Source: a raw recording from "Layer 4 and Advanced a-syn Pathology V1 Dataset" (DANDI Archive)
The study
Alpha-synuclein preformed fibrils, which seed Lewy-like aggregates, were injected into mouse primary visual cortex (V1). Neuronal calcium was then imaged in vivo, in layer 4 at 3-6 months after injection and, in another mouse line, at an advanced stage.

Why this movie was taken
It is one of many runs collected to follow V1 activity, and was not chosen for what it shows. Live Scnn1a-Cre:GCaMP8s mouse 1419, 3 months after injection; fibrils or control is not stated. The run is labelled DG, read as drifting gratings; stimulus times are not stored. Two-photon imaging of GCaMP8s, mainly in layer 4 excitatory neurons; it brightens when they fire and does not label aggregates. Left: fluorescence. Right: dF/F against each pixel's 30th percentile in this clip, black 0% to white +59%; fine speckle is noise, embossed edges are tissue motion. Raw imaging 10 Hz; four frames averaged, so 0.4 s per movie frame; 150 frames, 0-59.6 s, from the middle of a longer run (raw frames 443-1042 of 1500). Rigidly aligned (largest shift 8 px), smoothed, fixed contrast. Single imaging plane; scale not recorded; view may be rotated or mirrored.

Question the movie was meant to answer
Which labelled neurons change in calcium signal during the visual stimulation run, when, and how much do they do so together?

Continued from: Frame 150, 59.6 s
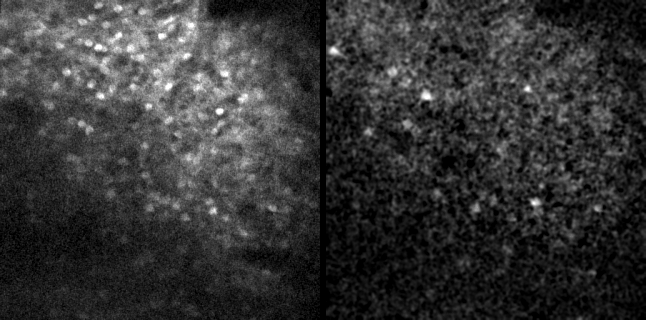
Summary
Layer 4 excitatory neurons receive thalamic input and excite one another. Firing admits calcium, which brightens GCaMP8s until pumps and buffers clear it. Through the 59.6 s, small, changing groups of neurons fire over a regular shared rhythm. Signal between somata steps up every 4.0 s, from 3.6 to 59.6 s, by about 7% on average and with no cycle missed, then mostly falls within 0.8-1.6 s. Additional rises fall between these beats, as at 18.0, 22.4 and 50.4 s.

A soma between the flank and upper band fires on most beats, weakly at 3.6, 39.6 and 43.6 s; an inner-margin cell recurs near every beat up to 28 s. Other cells follow their own timing: a touching flank pair dominates from 41 to 44.4 s and returns at 47.6-49.6 s, about eight scattered cells rise at 38.8 s, and eight to ten at 54.4-54.8 s. Inactive somata keep their contrast through the first 33 s, so focus shifts do not explain the early rises and lulls. Movement does distort 34.4-36.0, 55.2-56.0 and 56.8-57.2 s.

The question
The movie answers this largely. About a quarter of the active somata (19 of 81) carry a clear 4 s rhythm, against 14 of 86 in a second grating run and 0 of 84 in a spontaneous run from the same mouse. Grating runs in three other mice show shared power at the same period, weakly in one. A repeating grating is therefore the likeliest drive, and the rise scales with labelling, unlike stray light. Onset, orientation and direction remain unknown. Many peaks exceed the +59% display limit. Pairwise correlation averages 0.28, but only 0.01 once the signal around each cell is subtracted: the neurons share a broad drive and otherwise fire mostly separately. Pathology effects cannot be judged.

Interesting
1. The shared signal follows every beat, whereas most somata do not. In layer 2/3 of mouse V1, neuropil responds to gratings more reliably than neighbouring cells (PMC5519560); thalamic axons are not labelled here, so this signal probably pools dendrites and local axons. Confidence is high for the rhythm, moderate for a grating cause. Realigning to logged stimuli would test it.

2. Rhythmic cells differ in phase: the recurrent cells peak within about 0.4 s after the step, whereas a far-edge and a flank cell peak about a second before it. A lower-margin, a mid-band and two far-edge neurons fired at 50.4-51.2 s and again by 54.4 s. They may prefer another part of the cycle or share tuning. Confidence is low to moderate. Tuning curves and time-shuffled recurrence over the full run would test it.

3. The deepest lull, at 46.4 s, left labelled tissue 11% below baseline with somata still sharp, then the next beat raised it strongly. This could reflect brief quieting tied to arousal. Confidence is moderate for the lull, low for the cause. Record pupil and running, and compare fibril with control mice for altered response size and recovery.

